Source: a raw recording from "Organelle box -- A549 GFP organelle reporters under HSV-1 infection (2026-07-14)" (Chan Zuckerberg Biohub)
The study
Live A549 human lung adenocarcinoma cells, each well carrying one GFP-tagged organelle marker, are left uninfected or infected with mCherry-tagged herpes simplex virus 1 (HSV-1) at MOI 3 and imaged on a spinning-disk confocal every 3 h.

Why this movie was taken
It is one of 32 infected fields (wells C6, D6) with this marker; 17 uninfected fields (wells A6, B6) are the controls. It was not chosen for what it shows and may be uneventful. Four panels show one field: top left, GFP-tagged ATP1B3 (plasma membrane marker), a maximum projection that may not span the cells' whole depth; top right, label-free phase, one plane; bottom left, the virus's mCherry, which fills infected cells, one plane; bottom right, Hoechst (DNA), one plane. Six frames: 0, 3, 6, 9, 12 and 15 h after virus was added. Scale 0.351 µm per pixel. Fluorescence is shown with gamma 0.7 and fixed contrast; the brightest parts can saturate. Bleaching, drift and focus are uncorrected. Cells can move, divide or detach unseen between frames. Fields of one well may overlap and are not independent replicates.

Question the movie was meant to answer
None is stated for this field; in general, do the plasma membrane marker, cell shape, nuclei and viral mCherry signal change over 15 h after HSV-1 is added, and if so when and in which cells?

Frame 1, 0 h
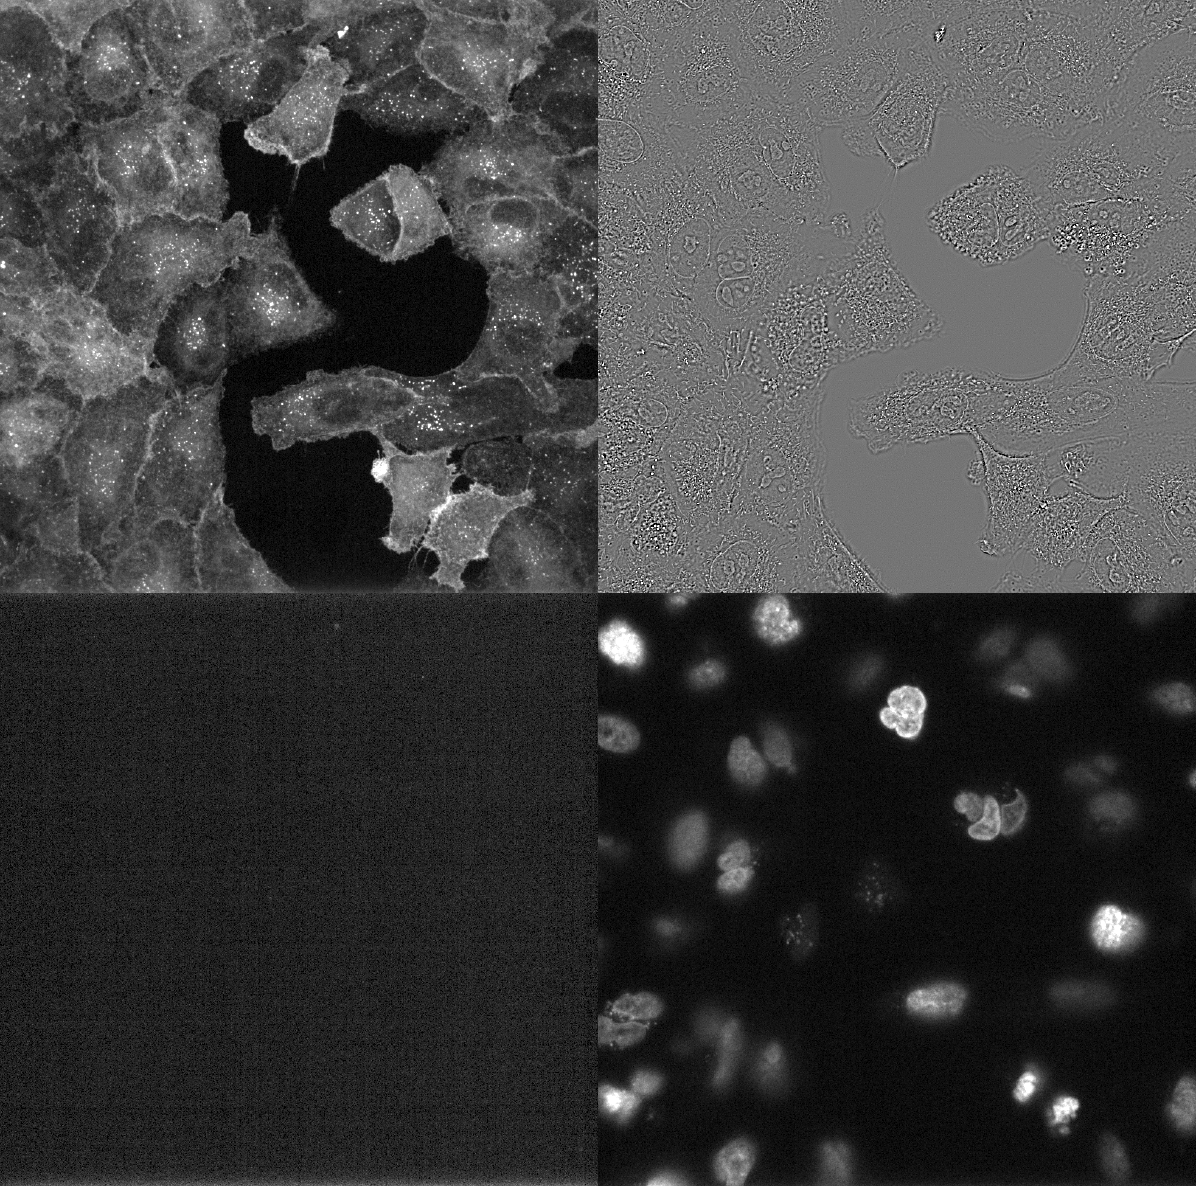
The system is a patchy A549 lung epithelial sheet that HSV-1 has only just reached, so this frame is effectively the pre-infection baseline. ATP1B3 is the β3 subunit of the Na,K-ATPase. It normally pairs with an α subunit in the ER, which lets the pump reach the cell surface and maintain the sodium and potassium gradients. Here it outlines cell borders and ruffled free edges and spreads over cell surfaces. It also marks intracellular puncta, probably endosomes, lysosomes or secretory carriers.

HSV-1 is known to fuse with host membranes, deliver its DNA to the nucleus, and replicate there while redirecting host transcription, trafficking and the cytoskeleton. The experiment asks whether the pump's distribution, cell shape and nuclei change as viral mCherry appears. No cell shows convincing mCherry yet, as expected before viral genes are expressed.

Most cells are flat and spread around an open gap, and one at its edge trails a thin process, suggesting migration. The population is already uneven: that cell has a lobed nucleus, a cell pair in the gap has lobed and crescent-shaped nuclei, and two contracted, ATP1B3-bright neighbours have compact, clumpy DNA. These two may be stressed or recently divided. Such irregularities cannot yet be credited to viral replication.

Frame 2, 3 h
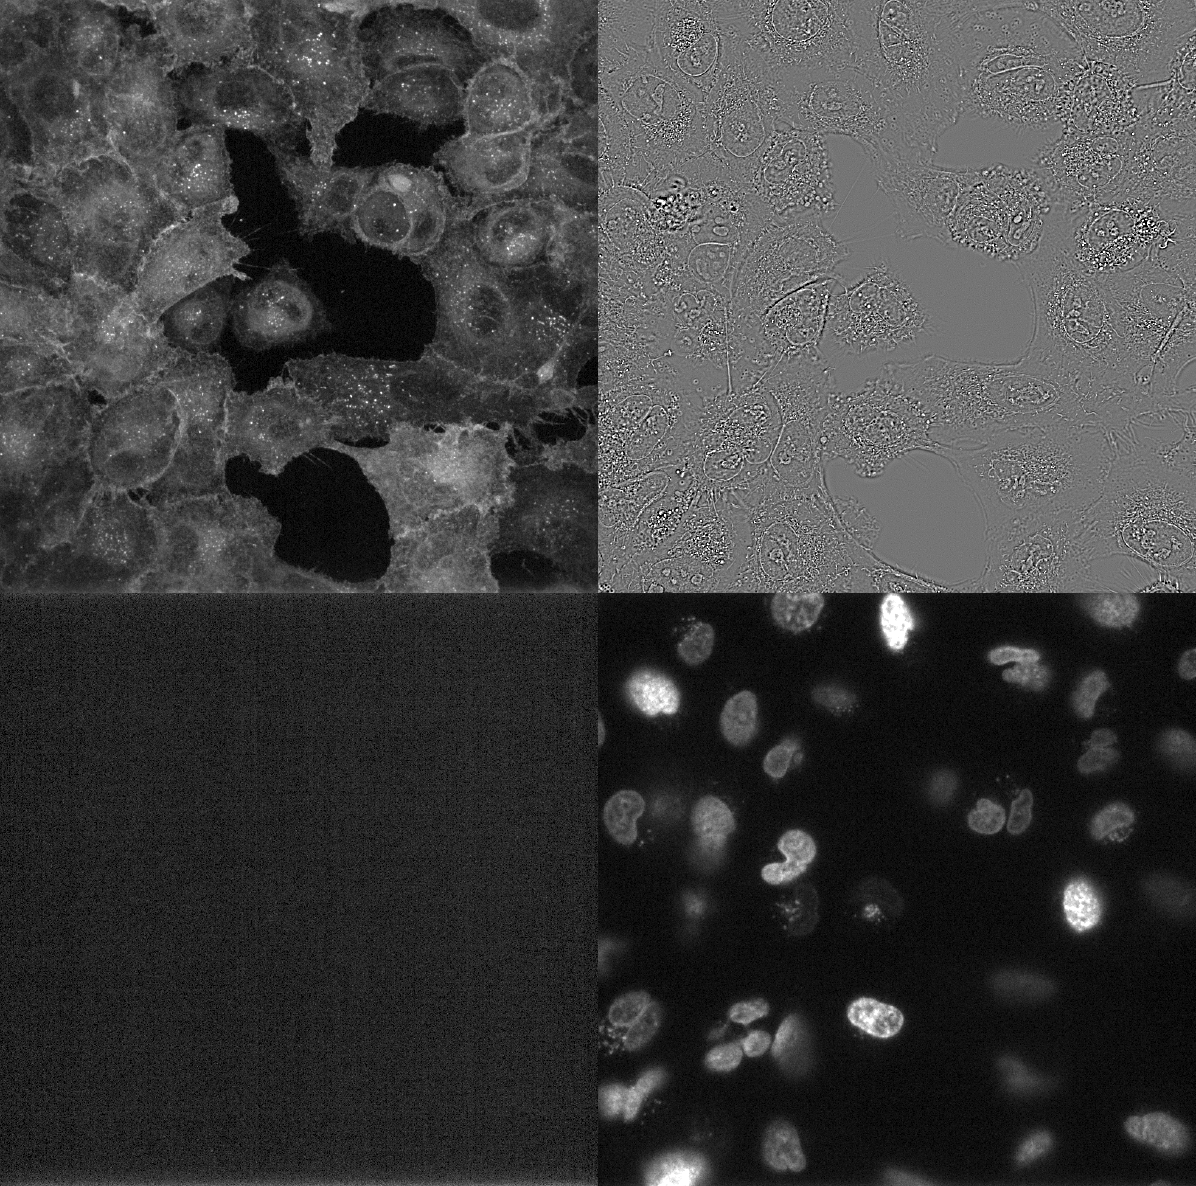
The epithelial cells are still moving and spreading normally, and there is no sign yet of viral takeover. mCherry remains at background at 3 h. HSV-1 immediate-early genes are usually active by now, so this means only that the reporter is undetectable, not that cells are uninfected.

The elongated cell has moved its bright nucleus across the gap and joined the opposite sheet, helping divide the opening, while other cells bridge it above. The two contracted, ATP1B3-bright neighbours have apparently flattened, and their compact DNA has given way to larger, dimmer nuclei. This favours daughters re-spreading after division over dying cells. The triangular cell, by contrast, has pulled in its edges and rounded, perhaps between migratory steps or as early infection stress.

In the gap pair, the crescent nucleus has become oval, so that distortion was probably reversible mechanical squeezing. ATP1B3 still marks borders and ruffles; its puncta look less prominent in many cells, but altered trafficking cannot be separated from bleaching or focus.

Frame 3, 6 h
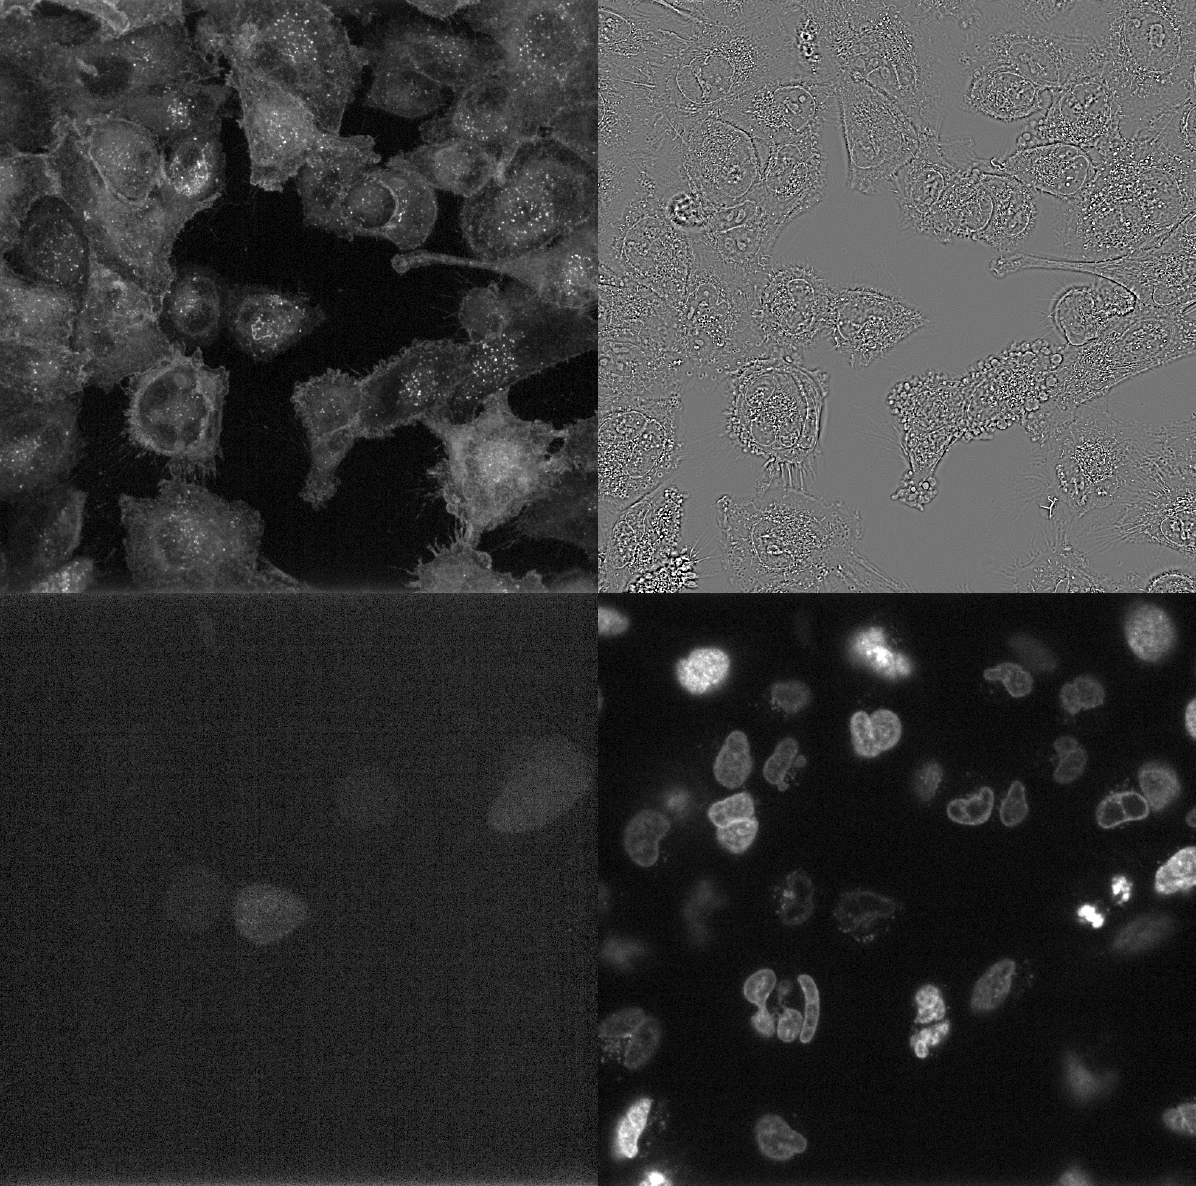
HSV-1 has now entered detectable gene expression, but unevenly. mCherry rises above background in the large cell on the right flank of the gap and in the triangular cell inside it, now pointed again. Only a trace shows in the triangular cell's rounded neighbour and in one cell at the gap's upper edge, a member of the pair that first held lobed and crescent nuclei. Nuclei of the flank and upper-edge cells show chromatin pushed into a bright rim around DNA-poor interiors, divided by a bridge in the flank cell. This fits viral replication compartments displacing host chromatin, as in other HSV-1 infections (PMC6832731), though no viral protein marks them. The triangular cell and its neighbour also look hollow, but their DNA has been dim since 0 h, so they are weaker evidence.

The sheet has also opened, its cell-free area doubling from 9% to 18% while uninfected sheets keep closing. Cells below the gap narrowed and blebbed, and another pulled away on retraction fibres. They lack visible mCherry, so infection not yet reported, stress or ordinary migration could explain each one. Right of the gap, one bright nucleus has given way to two dense DNA masses about 14 µm apart in a smooth, rounded cell and its tail, probably late mitosis rather than apoptotic fragments.

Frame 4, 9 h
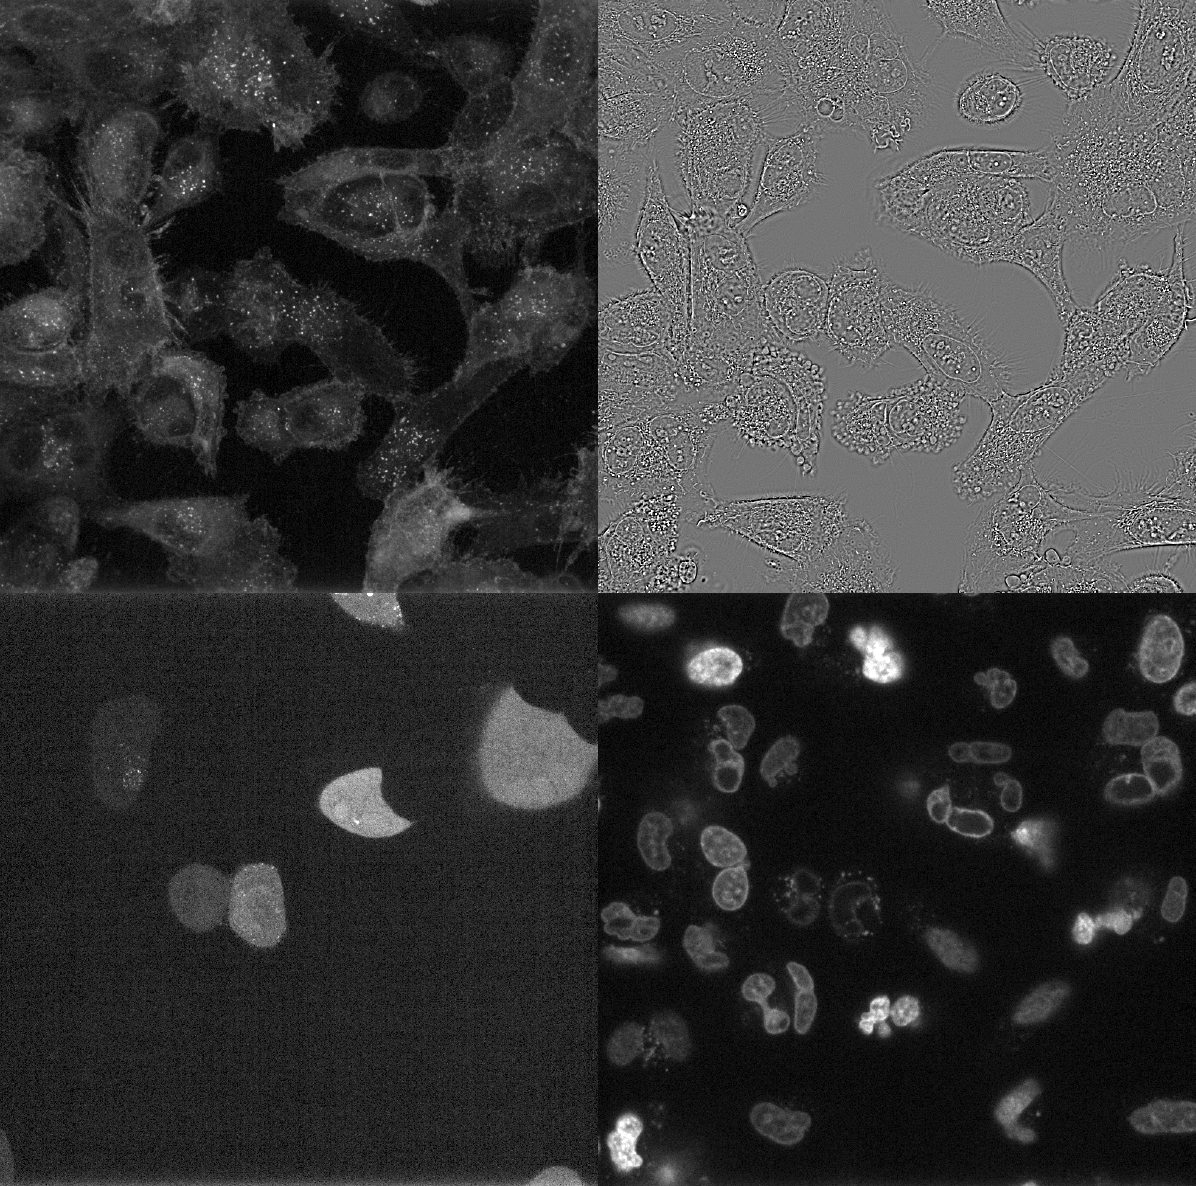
HSV-1 gene expression has accelerated: mCherry rises strongly in the right-flank cell and overtakes it in the upper-edge cell, which showed only a trace at 6 h. It strengthens in the triangular cell and its neighbour and appears in a few other cells, including one at the upper left. Most cells remain negative; in Vero cells, onset of an mCherry reporter also varied by more than 3 h between cells (PMC5671993). Each signal ends sharply at cell boundaries, so there is no sign of cell fusion.

Most in-focus nuclei of positive cells have DNA-poor interiors with rimmed chromatin, against about one in eight in negative cells, strengthening the case for replication compartments. The triangular cell has blunted and its neighbour is round, suggesting cytoskeletal change. ATP1B3 has dimmed in both, but also across the field, to about half its starting level, while uninfected fields keep two-thirds or more. The flank cell stays broadly spread, so expression does not yet impose one shape.

Blebbed cells below the gap still lack mCherry, so their stress cannot be tied to viral expression. The condensed DNA masses right of the gap have come together and loosened into larger, dimmer lobes inside a spread cell. This favours mitotic exit, probably without full separation, over apoptosis.

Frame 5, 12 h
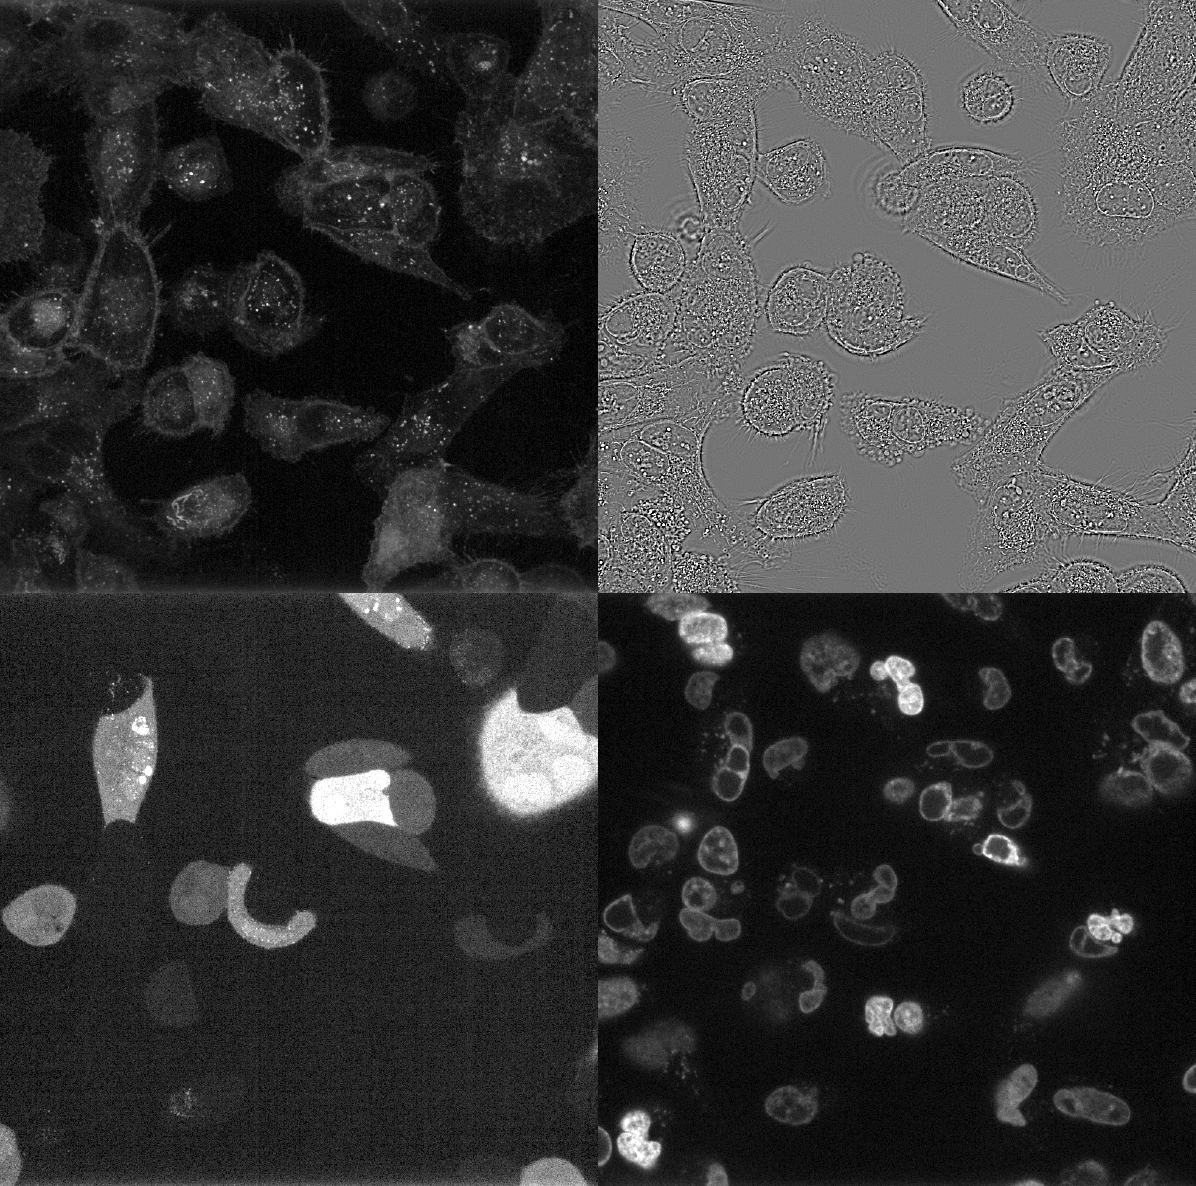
HSV-1 gene expression is now spreading through the population as well as intensifying within cells. The upper-edge cell is near saturation. Its three closely packed neighbours turn weakly mCherry-positive, and a rounded cell at the left turns clearly positive. Traces appear in a crescent-shaped cell at the right and in one of the rounded, previously blebbed cells below the gap. Delayed expression from the original inoculum or early secondary infection could explain them. Sharp steps in mCherry at their borders still argue against fusion.

In the right-flank cell, mCherry is brightest in areas matching its nuclear lobes, so the reporter accumulates there. The upper-left cell has brightened strongly, and its brightest mCherry bodies also lie within or against its hollow nuclei. The right-hand crescent wraps a cell that holds the bright, lobed nucleus left by the probable division and shows no convincing mCherry.

Adhesion is weakening: the cell-free area reaches 32%, and the upper cluster has lost its contacts with the right-hand cells, leaving a tapered tail. The triangular cell has become a crescent around an mCherry-negative cell, probably the elongated neighbour retracted against it. A contracted cell below shows ATP1B3 in tubules over its nucleus, perhaps remodelled endosomes or membrane folds, with mCherry specks inside the nuclear outline. Retraction also affects mCherry-negative cells, so infection alone is not proven as its cause.

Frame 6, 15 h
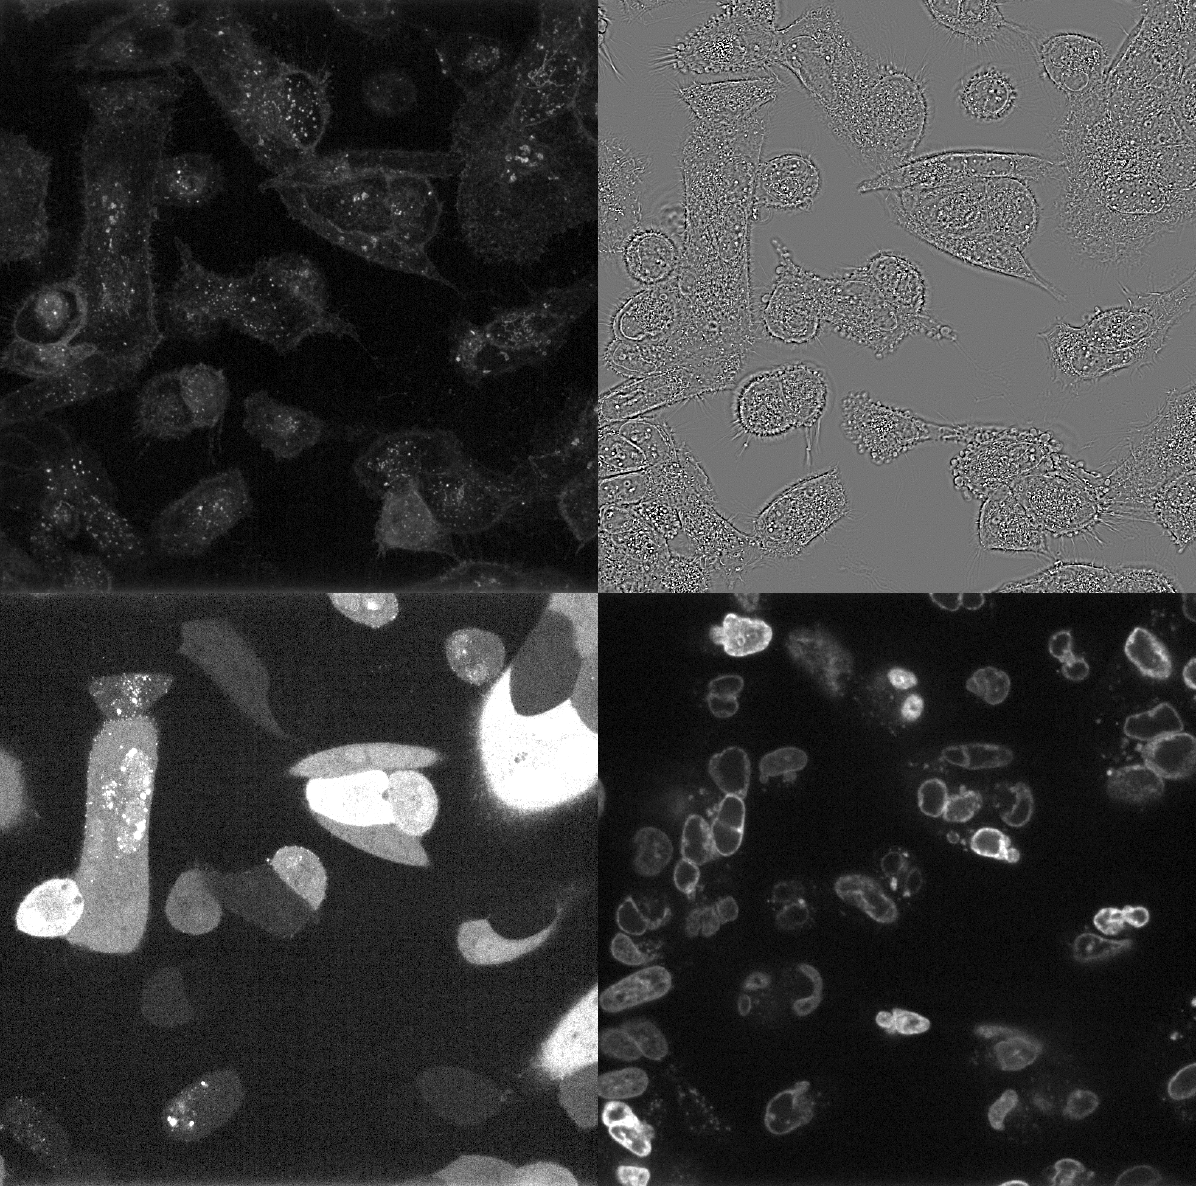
HSV-1 gene expression now extends to many more cells, and one pair has probably fused. The upper-left mCherry-positive cell and its previously negative neighbour below now form one long column. mCherry fills its cytoplasm almost evenly and the ATP1B3 border between them is gone. Several nuclei cluster inside: those toward the upper end are loaded with mCherry, while those lower down barely exceed the cytoplasm, as expected if two cells with different histories recently shared contents. Viral glycoproteins on infected cells can drive fusion, although it is rare in most HSV-1 infections (PMC5962101). Overgrowth, or displacement of the neighbour, remains possible across a 3 h gap. Elsewhere, sharp mCherry steps still separate cells.

The cluster's three dim cells brighten, as do the left-hand rounded cell and the right-hand crescent cell. The upper member of the cluster reaches the flank cell again. The cell enclosed by the triangular cell's crescent has spread between it and its old neighbour and become weakly positive, while the crescent has rounded into a cap.

At lower right, a heavily blebbed cell stays mCherry-negative while a smoother cell pressed against it turns faintly positive, and the narrowed, blebbed cell with condensed DNA is also negative. Blebbing and reporter expression therefore do not go together. ATP1B3 persists at surfaces and in puncta, but its mean signal over cells is about a third of its starting level, against 60–85% in uninfected fields.

